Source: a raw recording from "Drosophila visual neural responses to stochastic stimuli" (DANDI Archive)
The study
The authors image neurons of the motion-detection circuit in the optic lobe of living Drosophila by two-photon microscopy during visual stimulation. They alter ion channel expression in single cell types to ask how the timing of excitatory and inhibitory inputs relates to the speed tuning of motion detection. Tm3 is one of the excitatory inputs to the direction-selective T4 cells.

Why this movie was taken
It is one of many recordings, from manipulated and control flies, made to measure the responses of single cell types. This female fly carries RNAi against the calcium channel cacophony in Tm3. The single panel shows GCaMP6f in Tm3 axons (930 nm excitation), brighter when calcium rises. The clip is an excerpt of 59.69 s, 195 frames about 0.31 s apart, each the average of 4 raw frames, so faster changes are blurred. The imaging rate is taken as 13 Hz, though a header in the file says 3 Hz. Frames appear already motion-corrected, are lightly smoothed and have fixed contrast; bleaching is not corrected. Stimulus identity and times and the scale are not stored; stripes or uniform flicker are probably stray stimulus light. Orientation may be rotated or mirrored.

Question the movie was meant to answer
How does calcium in Tm3 axons vary over time during visual stimulation when cacophony is targeted by RNAi?

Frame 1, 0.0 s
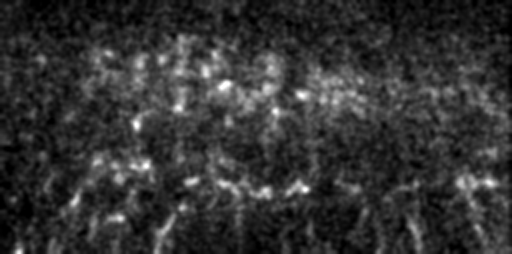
Tm3 neurons are columnar cells that carry light-increment (ON) signals across the medulla, with one arbor set repeated across visual space. In other work, brightening hyperpolarises L1, which releases less glutamate; relief of that inhibition, with a GABAergic contribution, lets Tm3 depolarise (PMC6845231). Voltage-gated calcium channels in Tm3 then open, and its terminals release acetylcholine onto T4 dendrites in medulla layer 10 (PMC5435463), while the axon continues to the lobula. Cacophony is the pore-forming subunit of the main presynaptic (Cav2-type) channel, so its knockdown in Tm3 should reduce or reshape calcium entry. GCaMP6f reports the net calcium, not voltage or transmitter release.

Here both arbor levels carry a clear, uneven signal. The broad band of bouton-like spots is probably the output arbor near layers 9 and 10, because faint oblique fibres on its far side resemble axons leaving through the inner chiasm. A sparser zone crossed by faint neurites separates it from a second row of varicosities, plausibly the layer 5 arbor, from which thin processes run on, probably toward the outer medulla. The orientation is not given, so these layers stay tentative. In the close-up, a few swellings stand well above their neighbours. They may hold more calcium, or simply more indicator or membrane in focus; one frame cannot separate these, nor show whether this is a resting or an active level or whether the knockdown has altered it.

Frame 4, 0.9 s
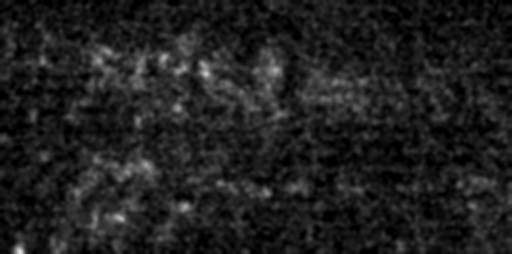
Tm3 axons lose much of their GCaMP6f signal in under a second, in both arbor bands. Most hold their level for the first 0.3 s, then fade over the next two frames, the second row of varicosities to a faint trace and many of the thin processes beyond it almost to nothing. If this is calcium, Tm3 is probably repolarising after an ON response or being hyperpolarised by darkening: voltage-gated channels close, pumps and exchangers clear the ion, and the indicator releases it. GCaMP6f can follow a fall this fast. The bright opening was then probably an active state rather than a baseline.

The loss is uneven, however. Some of the brightest boutons nearly vanish while close neighbours and a cluster in the first band persist, and the outlines of fine neurites change. The tissue between arbors darkens only a little, and the bright arbors still lose nearly half of their excess over it, so less stray light cannot explain most of the drop. A shift in focal depth could still add to it, and no knockdown effect can be read from this decline.

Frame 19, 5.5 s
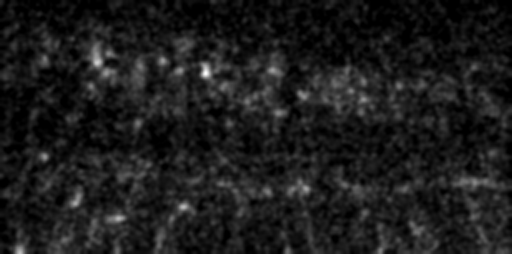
Tm3 axons stay at a low, uneven calcium level for about four seconds, then their finer branches become visible again. The same few boutons in the first arbor band keep their signal throughout, flickering no more than the noise, so these terminals probably hold a steady load of calcium or indicator. A cluster in the second band fades further by about 2.5 to 3 s and recovers only faintly.

Between 4.9 and 5.5 s, several thin processes beyond the second band reappear, regaining about a third of what they had lost since the opening, with a smaller gain in the second band and almost none in the first. A new ON depolarisation beginning to admit calcium could explain this. Stray light changes in the same frame, darkening the tissue around the first band and lightening it slightly around the processes, but the processes gain more than their own surroundings. Less stray light could not brighten them, although a small focal shift could. Without stimulus times, one weak, partial recovery cannot show whether losing cacophony blunts Tm3 responses.

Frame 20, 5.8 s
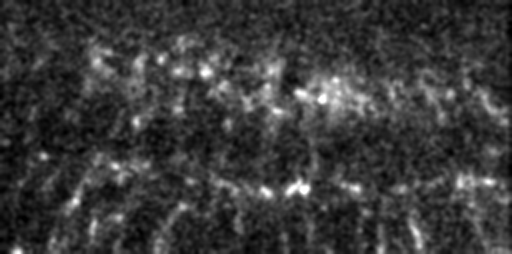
Tm3 axons regain strong GCaMP6f signal within a single 0.3 s step, most clearly as a calcium rise at discrete terminals. The central cluster in the second band brightens sharply. In the first band a bouton barely visible before becomes one of the brightest, and the surrounding arbor fills in. A faint neurite crossing the sparse zone also emerges, probably an axon shaft linking the two levels. An ON depolarisation opening calcium channels in many columns would act this fast. If so, some calcium entry survives the knockdown, through residual cacophony or other channel types, though its size means little without a control.

The tissue between and outside the arbors brightens too, so stray stimulus light may contribute, but the boutons gain far more than this background. Some terminals stay level or dim, including one of the first band's brightest, so a focal shift remains possible. Still, gains in both bands favour calcium more than the weak return at 5.5 s did.

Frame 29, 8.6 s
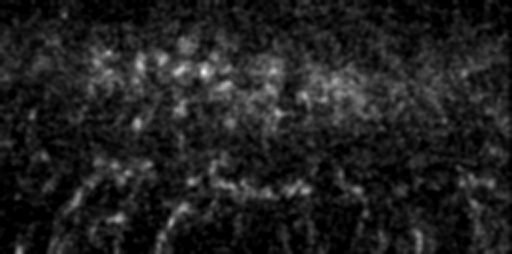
Tm3 terminals keep much of the calcium they gained at 5.8 s, but it fluctuates and drifts down over the next 2.8 s. In the first band, the bright boutons opposite the central cluster fall sharply within 0.3 s, then rebound by 7.1 to 7.4 s before falling again. Other first-band boutons, including one bordering the sparse zone, peak only at 6.5 s. The central cluster, in the second band, stays fairly bright at 6.2 s, drops by 6.8 s and regains a little at 7.4 s. Repeated brief depolarisations, each followed by channel closure and extrusion, would fit better than one decaying response, and columns that see brightening at different moments could stagger the peaks.

Other Tm3 branches do not follow. Several first-band boutons on the other side of the arbor field persist, and a curved process beyond the second band stays clear. At 8.6 s the second band and its processes seem to dim sharply while the first band holds, but the surrounding tissue darkens by a similar amount around the second band and brightens around the first. Most of that contrast is therefore stray light that differs between the two levels, and both keep about half of their active signal. The decline cannot be attributed to cacophony knockdown.

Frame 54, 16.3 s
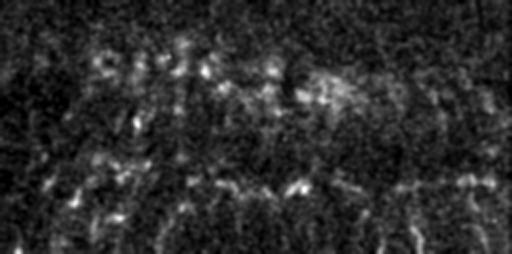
Tm3 axons pass through another strong calcium episode, a quiet period and a second recovery. By 9.8 s both arbor bands, the shafts between them and the axons beyond the second band are bright, so the dimming at 8.6 s was a dip rather than the end of the response. By 11.1 s most terminals have collapsed and stay low through 15.1 s, then many recover by 16.3 s, including the central cluster and a bouton in the sparse zone.

With the earlier cycle, this suggests alternating states of roughly five seconds each, plausibly stimulus epochs that repeatedly depolarise Tm3. Because the same boutons return in place, lasting focal drift explains less of the earlier losses than I suggested, although background also rises and banding marks the quiet periods, so stray light still contributes.

One first-band arbor differs: it brightens at 13.8 to 15.1 s while its neighbours are low, then dims by 16.3 s. Columns may see different contrast, or focus may shift locally. Calcium entry evidently persists despite the RNAi, but its reduction cannot be judged here.

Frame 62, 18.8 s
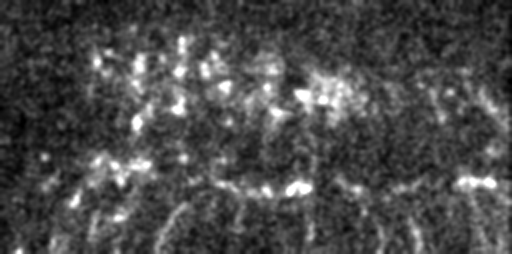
Tm3 axons dip only partly and then climb to a strong, widespread calcium signal, so the recovery at 16.3 s was not a steady state. Both arbor bands dim by 17.2 s and are still soft at 17.5 s, but above their surroundings they keep about two-thirds of what they had gained since the quiet period. At 17.8 s one first-band arbor brightens sharply ahead of most neighbours, along with the central cluster. More boutons follow by 18.5 s, and at 18.8 s the dense first-band patch, both ends of the second band and a shaft crossing the sparse zone are all bright.

This staggered rise over about 1.3 s is what columns viewing different local contrast could produce, with repeated depolarisations adding calcium faster than extrusion removes it. At 17.2 s the tissue outside the arbors falls below even its quiet level, and it peaks at 18.8 s, so stray light exaggerates both the dip and the final rise; the boutons gain far more. A display that turns both darker and brighter than its resting level would do this, and Tm3 may be following it. The dip fits faster drive inside one active state. Calcium can still rise broadly despite the RNAi, but without a control its deficit, if any, stays unknown.

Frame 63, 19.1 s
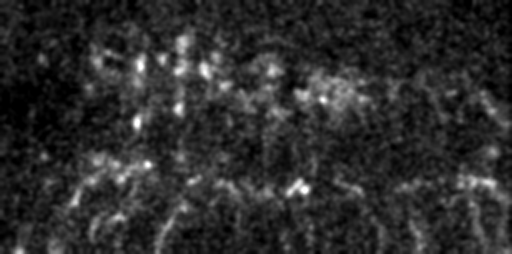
Tm3 axons lose much of the 18.8 s peak within a single 0.3 s step, in both arbor bands at once. The dense first-band patch fades to a haze with one bouton still bright, its bright neighbour drops sharply, and the varicosities at both ends of the second band and the shaft crossing the sparse zone dim. If this is calcium, the last depolarisation was brief: channels closed and extrusion took over, with the indicator near its own limit for following the fall.

The loss is graded. The central cluster keeps a strong signal, now seen as separate swellings, and several first-band boutons and the curved axon beyond the second band also persist. Slower clearance, continued local drive or more indicator there could explain this.

The tissue between arbors darkens too, so the widespread brightness at 18.8 s probably included more stray light than I allowed. The rapid drop therefore cannot be read as a decay rate set by losing cacophony.

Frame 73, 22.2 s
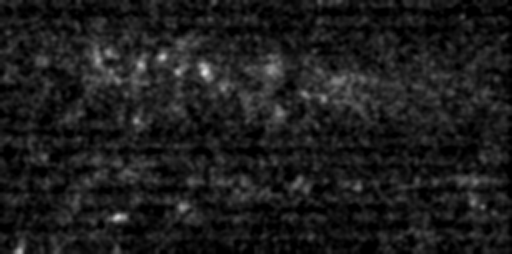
Tm3 axons pass through one more broad calcium rise and then fall quiet, so the drop at 19.1 s was a dip within an active period, not the end of the response as I suggested. After slightly lower signal at 19.7 s, both arbor bands and the processes beyond surge within 0.3 s at 20.0 s, including varicosities beside the central cluster, and the dense first-band patch peaks one frame later. They weaken by 20.6 s, collapse by 21.2 s and stay low through 22.2 s.

Active spells from about 6 and 16 s, each followed by quiet, revive the idea of roughly five-second epochs, with faster drive within them. Closed calcium channels and extrusion would explain the quiet state. The same few first-band boutons persist in place, as does one varicosity beyond the second band. This argues against a large focal shift and suggests higher resting calcium or more indicator there. Background also peaks at 20.0 to 20.3 s and banding returns with the quiet, so stray light inflates the contrast. The RNAi's effect remains unmeasurable without a control.

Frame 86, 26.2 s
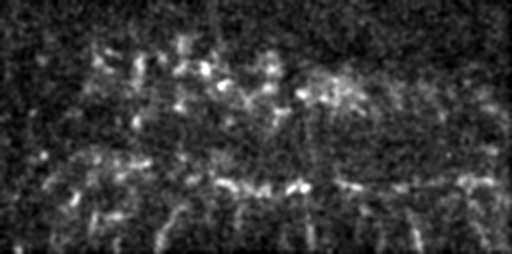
Tm3 axons stay quiet until about 25.5 s, then enter a third broad calcium rise within roughly 0.6 s. Boutons across the first band, the chain of varicosities including the central cluster, and the processes beyond the second band all brighten. A common ON depolarisation reopening calcium channels in many columns probably drives this. Active spells now begin near 6, 16 and 26 s, so the roughly ten-second cycle of drive and rest looks regular, as a repeated stimulus would produce.

The thin processes lead. At 25.5 s several faintly reappear, as at 5.5 s, though this is barely above the noise. By 25.8 s they have most of their active signal while both bands have about half, and all are bright by 26.2 s. Small-volume neurites may load calcium faster, although image rows scanned slightly later would also seem to lead. The steady varicosity beyond the second band gains only modestly, about 1.4-fold when active against nearly threefold in the processes, so much of its brightness is probably indicator or unresponsive calcium.

Tissue outside the arbors first falls below its quiet level at 25.5 s and then brightens, but far less than the boutons, as if the display darkened just before the drive. Recruitment is repeatable despite the RNAi; any deficit still needs a control.

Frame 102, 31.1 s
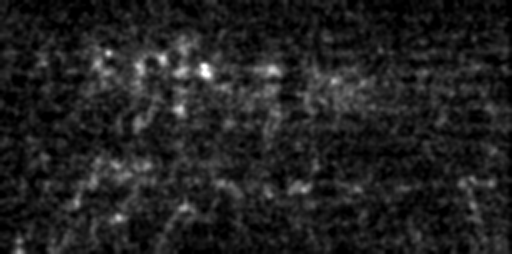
Tm3 terminals hold raised calcium through about four more seconds, then begin to fall quiet after 30.8 s, ending a third active spell of roughly five seconds. This strengthens the ten-second cycle of drive and rest. Both bands dip slightly at 27.7 s, partly with the background, and recover by 28.6 s. In other work Tm3 responds transiently to a light step (PMC6845231), so this plateau probably reflects repeated depolarisations whose calcium transients merge, rather than one maintained ON step.

The fall at 31.1 s then spares particular terminals. One first-band bouton stays bright, while its close neighbour and another bouton, among the brightest at 30.2 s, nearly vanish; most of the processes beyond the second band fade too, and the two bands keep on average about a third of their active signal. Loss of uniform stray light cannot explain such opposite fates among close neighbours, although background falls and banding returns. Channel closure and calcium extrusion fit the responsive boutons, with some terminals lagging. Calcium therefore still reaches a sustained level under the RNAi, without showing normal entry.

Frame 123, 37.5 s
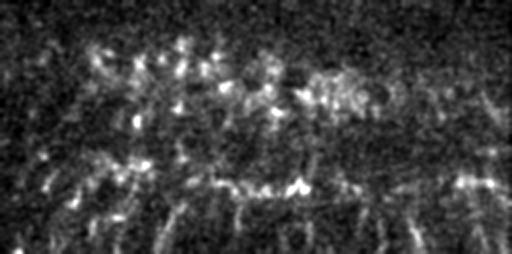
Tm3 axons finish a quiet phase and enter a fourth broad calcium rise, in step with the roughly ten-second cycle. The spells beginning near 6, 16, 26 and now 36 s are best explained by a repeated stimulus. Both bands stay low through 35.4 s, then rise together at 35.7 s to about 40% of their usual active level, with the processes beyond the second band ahead at about 60%. The signal dips at 36.3 s, recovers, dips again at 37.2 s, and reaches full strength in a single step at 37.5 s, with boutons in both bands, one in the sparse zone and many processes bright. Weak or brief depolarisations followed by a stronger one would produce this.

The first-band bouton still bright at 31.1 s returns to its own, rather high, quiet level by about 32 s. It therefore lagged its neighbours by less than a second rather than holding calcium through the rest. At 37.5 s several neighbours outshine it, so terminals do not rank the same way in every cycle.

At 36.3 s tissue between the bands darkens to below its quiet level, and at 37.5 s background rises, so stray light exaggerates both changes without accounting for them. Repeatable calcium entry survives the RNAi, but its deficit remains unknown.

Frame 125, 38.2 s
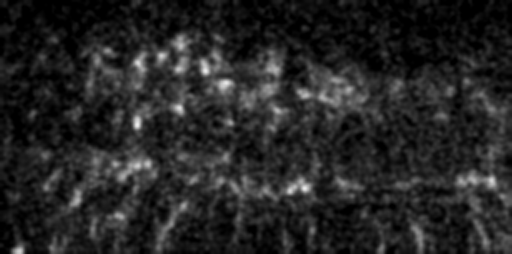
Tm3 axons lose part of their newly raised calcium signal within about 0.7 s, while keeping the pattern of active terminals. A bouton bordering the sparse zone, part of the second band beneath it and many processes beyond fall first, at 37.8 s. The dense first-band patch, its bright neighbour and the central cluster hold most of their signal at 37.8 s and drop at 38.2 s, the cluster with its separate swellings still visible. Some first-band boutons fade little throughout. Brief closure of calcium channels between repeated depolarisations, with extrusion continuing, could produce this, with the stagger reflecting local contrast or clearance.

The tissue outside the arbors darkens sharply at 37.8 s, to below its quiet level, so the early softening of the whole picture is largely lost stray light. It also suggests that the display turned dark just as Tm3 calcium began to fall. Because the outlines largely hold, a large focal shift is less likely. Earlier spells also dipped within a few seconds of onset, so this is plausibly modulation within the active epoch rather than its end. It gives no clean measure of how losing cacophony affects decay.

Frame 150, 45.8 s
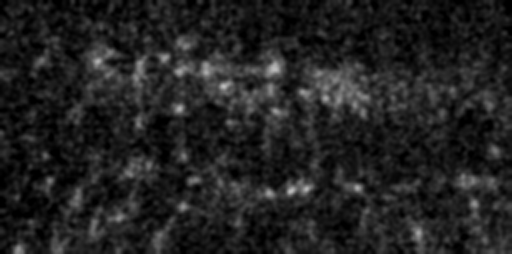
Tm3 axons complete their fourth active spell, fall quiet, and begin a fifth recovery. The calcium signal rebounds by 39.4 s, dips by about half of its gain at 40.0 s, and surges back by 40.3 to 40.6 s in both bands and the processes beyond, confirming that the 38.2 s loss was a dip within the epoch. It has mostly collapsed by 41.2 s and stays low through 44.6 s. By 45.8 s both bands regain about 40% of their active level, on schedule for the ten-second cycle, so repeated drive probably reopens calcium channels.

One first-band arbor at the edge of the field does not follow. It averages somewhat brighter during this rest than during the active spell before it, and softens by 45.8 s. The arbor that brightened at 13.8 to 15.1 s while its neighbours were low is the same one. A column outside the stimulated part of space, or one inhibited while its neighbours are driven, could behave this way; stimulus-locked focal movement remains possible.

Recovery is uneven: one of two boutons bordering the sparse zone returns clearly, the other stays weak. This may be an early stage of the rise, so it says nothing yet about fading responses or the RNAi.

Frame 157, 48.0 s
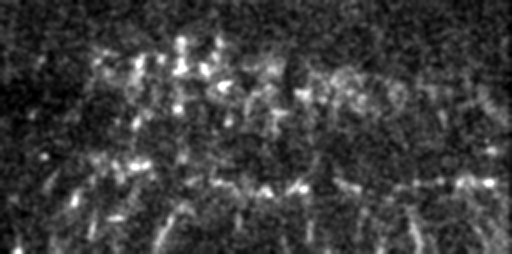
Tm3 axons turn the partial recovery at 45.8 s into a full fifth active spell, then add a second calcium step within it. By 46.2 to 46.5 s boutons in both bands and the processes beyond have brightened, the processes reaching their active level first. They hold an uneven plateau to 47.7 s, then many surge by 48.0 s, including the first-band column bordering the sparse zone and the second-band varicosities opposite it. Renewed depolarisation on top of calcium not yet cleared would produce this, supporting repeated drive within each epoch.

The weak bouton noted at 45.8 s is clear from 46.2 s and strong by 48.0 s, so it was recruited late rather than failing to respond.

The dense first-band patch barely joins the last surge: it holds the level it had reached at 46.5 s. Uniform stray light cannot explain a surge in some columns beside a steady patch, although background rises too; different local contrast or a slight focal tilt could. Calcium entry still recruits strongly in the fifth cycle despite the RNAi, without showing it is normal.

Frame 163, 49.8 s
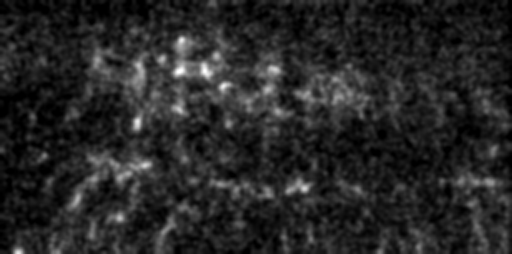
Tm3 axons do not hold the surge seen at 48.0 s. Their calcium signal dips by 48.3 s, partly rebounds at 48.6 s, sags by 49.2 s, surges again in some columns at 49.5 s and falls in most by 49.8 s. What I called a second calcium step was therefore one of several brief peaks. Repeated depolarisation alternating with channel closure and extrusion fits, although the 48.3 s drop and rebound are near GCaMP6f's speed limit and the background dips too, so stray light probably exaggerates them.

The peaks differ between columns. The central cluster is strongest at 48.0 to 48.6 s, whereas first-band arbors and the two boutons bordering the sparse zone surge at 49.5 s with the nearby second-band varicosities. Columns seeing contrast at different moments could cause this, as could local focus shifts. By 49.8 s both of those boutons lose signal, one of them more than its partner but neither to its quiet level, and many processes beyond the second band fade. This may be another dip or the start of the quiet phase, and cannot define a knockdown-dependent decay.

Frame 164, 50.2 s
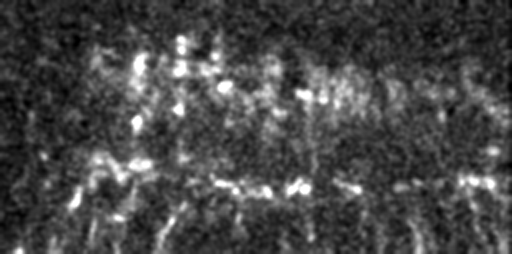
Tm3 axons surge again in one 0.3 s step, so the fall at 49.8 s was another dip within the fifth active spell, not its end. Renewed ON depolarisation probably reopened calcium channels across many columns before earlier calcium had cleared. The central cluster and the varicosities along its chain brighten sharply, as do first-band boutons and the processes beyond the second band. A shaft crossing the sparse zone links a bright first-band bouton to the neighbourhood of the central cluster, consistent with calcium rising along one column at both levels.

The two boutons bordering the sparse zone are both bright again, so the loss at 49.8 s was transient.

Tissue outside the arbors also brightens, so stray light adds to the rise, though boutons gain far more. A first-band bouton that is bright even in the quiet phases hardly changes, which uniform light cannot explain; it may already be near its maximum, or its column may see different contrast. Tm3 calcium can still rebound quickly under the RNAi, but whether the rise is smaller or slower than normal needs controls.

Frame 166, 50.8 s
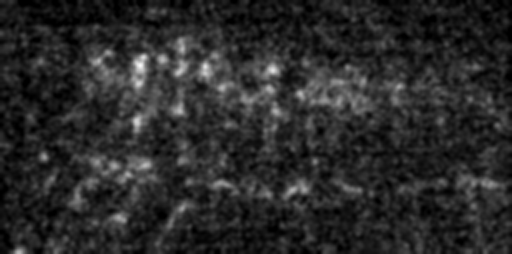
Tm3 axons hold most of the 50.2 s surge for one more step, then lose calcium signal across both bands by 50.8 s. At 50.5 s the central cluster stays strong and one bouton at the first band's inner edge even brightens, while parts of the second band soften. Then the cluster shrinks to a faint outline, and the crossing shaft and most processes beyond the second band nearly vanish, whereas the first band keeps more of its signal. Loss of ON drive, with channel closure and extrusion, probably ends the fifth spell: earlier spells collapsed near 11, 21, 31 and 41 s. Thin processes may clear calcium sooner than the larger terminals. One frame cannot yet exclude another dip.

Background falls and banding returns in the same step, so loss of stray light or a focal change probably adds to a drop near GCaMP6f's limit. The boutons lose far more than the background, and unevenly: a strong first-band bouton fades while a nearby one largely persists. The speed therefore gives no extrusion rate and no measure of the RNAi's effect.

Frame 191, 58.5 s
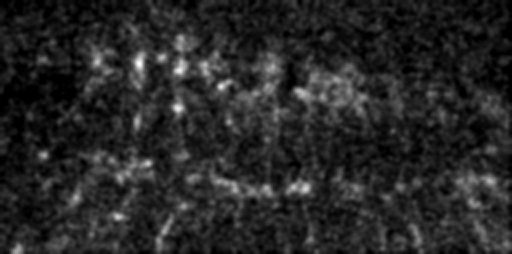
Tm3 axons finish their fifth calcium spell, rest, and begin a sixth, confirming that the drop at 50.8 s ended the spell. Both bands stay low from 52.0 to 54.8 s. Partial recovery appears by 56.0 s and holds near half of the active level until 56.6 s, and boutons in both bands and the processes beyond are bright by 57.2 s. This sixth onset near 56 s fits a repeated stimulus that reopens calcium channels about every ten seconds.

At 56.0 s the processes beyond the second band have regained over half of their active signal, the second-band chain over a third and the first band about a quarter, though both boutons bordering the sparse zone are already visible. Thin neurites may load calcium faster, and because the difference lasts several frames, row-by-row scanning cannot fully explain it; stray light that differs between levels could contribute. Those two boutons returned unequally at 45.8 s, so their recruitment order is not fixed.

By 58.5 s many varicosities, much of the first band and the background dim, while one of those boutons holds or rises slightly, a change too small to interpret alone. Calcium entry recurs without obvious run-down despite the RNAi, but only controls could reveal a deficit.

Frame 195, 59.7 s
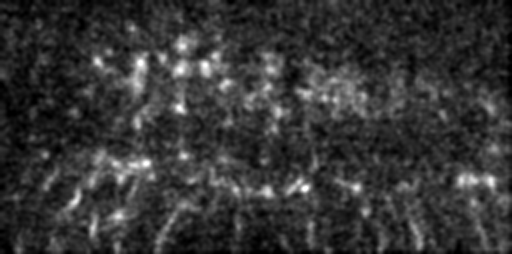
Tm3 axons dip and surge again inside the sixth active spell, so the dimming at 58.5 s was not its end. First-band arbors stay soft through 59.1 s, while the central cluster, part of its chain and one bouton bordering the sparse zone already brighten. By 59.4 s both bordering boutons, the first-band arbors above them and the nearby second-band varicosities are bright. Renewed ON depolarisation probably let calcium in before the last load was cleared. The stagger may reflect local contrast, or faster loading of small processes.

At 59.7 s those two boutons and the central cluster soften, yet a neighbouring first-band bouton and the varicosities at the far end of the second band hold or gain. Stray light shifts unevenly in this step, brightening the tissue around the first band and darkening it around the second, so only differences between neighbours at one level can be trusted, and these are modest.

The recording stops mid-spell. Tm3 calcium entry recurs about every ten seconds despite the RNAi, with faster fluctuations within each spell; whether cacophony loss makes it smaller or slower needs controls and stimulus times.

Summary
Tm3 neurons carry ON signals through repeated medulla columns and excite T4. In other work, brightening relieves inhibition downstream of L1, with a GABAergic contribution, and Tm3 depolarises (PMC6845231); voltage-gated channels such as cacophony then admit calcium that drives acetylcholine release. GCaMP6f reports only the net calcium.

Here Tm3 axons alternated between roughly five seconds of raised calcium and five of quiet. Calcium was raised at 0.0 s and fell by 0.9 s, probably the end of an earlier spell. Broad rises then began near 6, 16, 26, 36, 46 and 56 s. The first five ended near 11, 21, 31, 41 and 51 s, and the recording stopped during the sixth. Both arbor bands and the processes beyond the second band took part. The broad first band is probably the output arbor of layers 9 and 10, because faint oblique, chiasm-like fibres lie beyond it; the processes past the second band are then shafts toward the outer medulla rather than axons leaving it. Staggered dips and surges filled each spell, as at 18.8 to 20.0 s and 48.0 to 50.2 s. Tissue outside the arbors flickered both above and below its quiet level during spells, as stray light from a changing display would. Repeated visual drive, followed by channel closure and calcium extrusion, probably explains the cycle. Stray light exaggerates the fluctuations and differs between the two bands within a frame, and small focal shifts remain possible.

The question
The movie answers this partly. With cacophony targeted, calcium in Tm3 axons still rises repeatedly, in many columns at once, with no run-down over six spells. Typical boutons and processes rise about two- to threefold over their quiet level, after allowing for local background. The active frames at 16.3, 48.0 and 59.7 s, against the quiet ones at 22.2 and 34.5 s, show this, and the rises at 5.8, 25.5 to 26.2 and 37.5 s show recruitment. Some calcium entry therefore probably persists, through residual cacophony or other channels.

The movie alone cannot show whether responses are smaller, slower or differently tuned. In one control clip from this dataset Tm3 also cycles about every ten seconds, with dips and surges inside each spell. The spread from low to high signal is about 2.4-fold in that control, 2.1-fold here, and from 1.1- to 3.8-fold in four other knockdown flies. Fields of view and stimuli may differ, so with one control this shows neither a deficit nor its absence. There is no knockdown measure or stimulus time, within-spell peaks may be blurred or aliased by averaging, and the ten-second period depends on the assumed 13 Hz rate.

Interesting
1. One Tm3 arbor at the edge of the first band never joins the cycle. It was on average about 15% dimmer in each of five active spells than in the rest that followed, and its brightening at 13.8 to 15.1 s is one example. Its column may look past the stimulated area, or be inhibited while neighbours are driven. I am fairly sure it is not driven, but not that it is suppressed. Receptive-field mapping with a calcium-insensitive red marker would separate these.

2. The thin processes beyond the second band recover ahead of the first band at the start of each spell (for example 25.8, 35.7 and 56.0 s), with the second band often in between, and they also fade sooner at the end of several (31.1, 41.2 and 50.8 s). Small neurites may load and clear calcium faster, or channels may differ between layers. Confidence is moderate for the pattern and low for the cause, since scan order and uneven stray light could add to it. Faster volumetric imaging with known stimulus times, plus tagged channels, would test it.

3. A few first-band boutons stay bright through the quiet phases and gain less in the spells. One still bright at 31.1 s returned to its own high quiet level by about 32 s, so it lagged by less than a second. These boutons probably contain more indicator or resting calcium rather than clearing very slowly. I am moderately sure of the persistence, but not its cause. Ratiometric imaging, extrusion blockers and more control flies would test whether clearance differs and whether the RNAi matters.

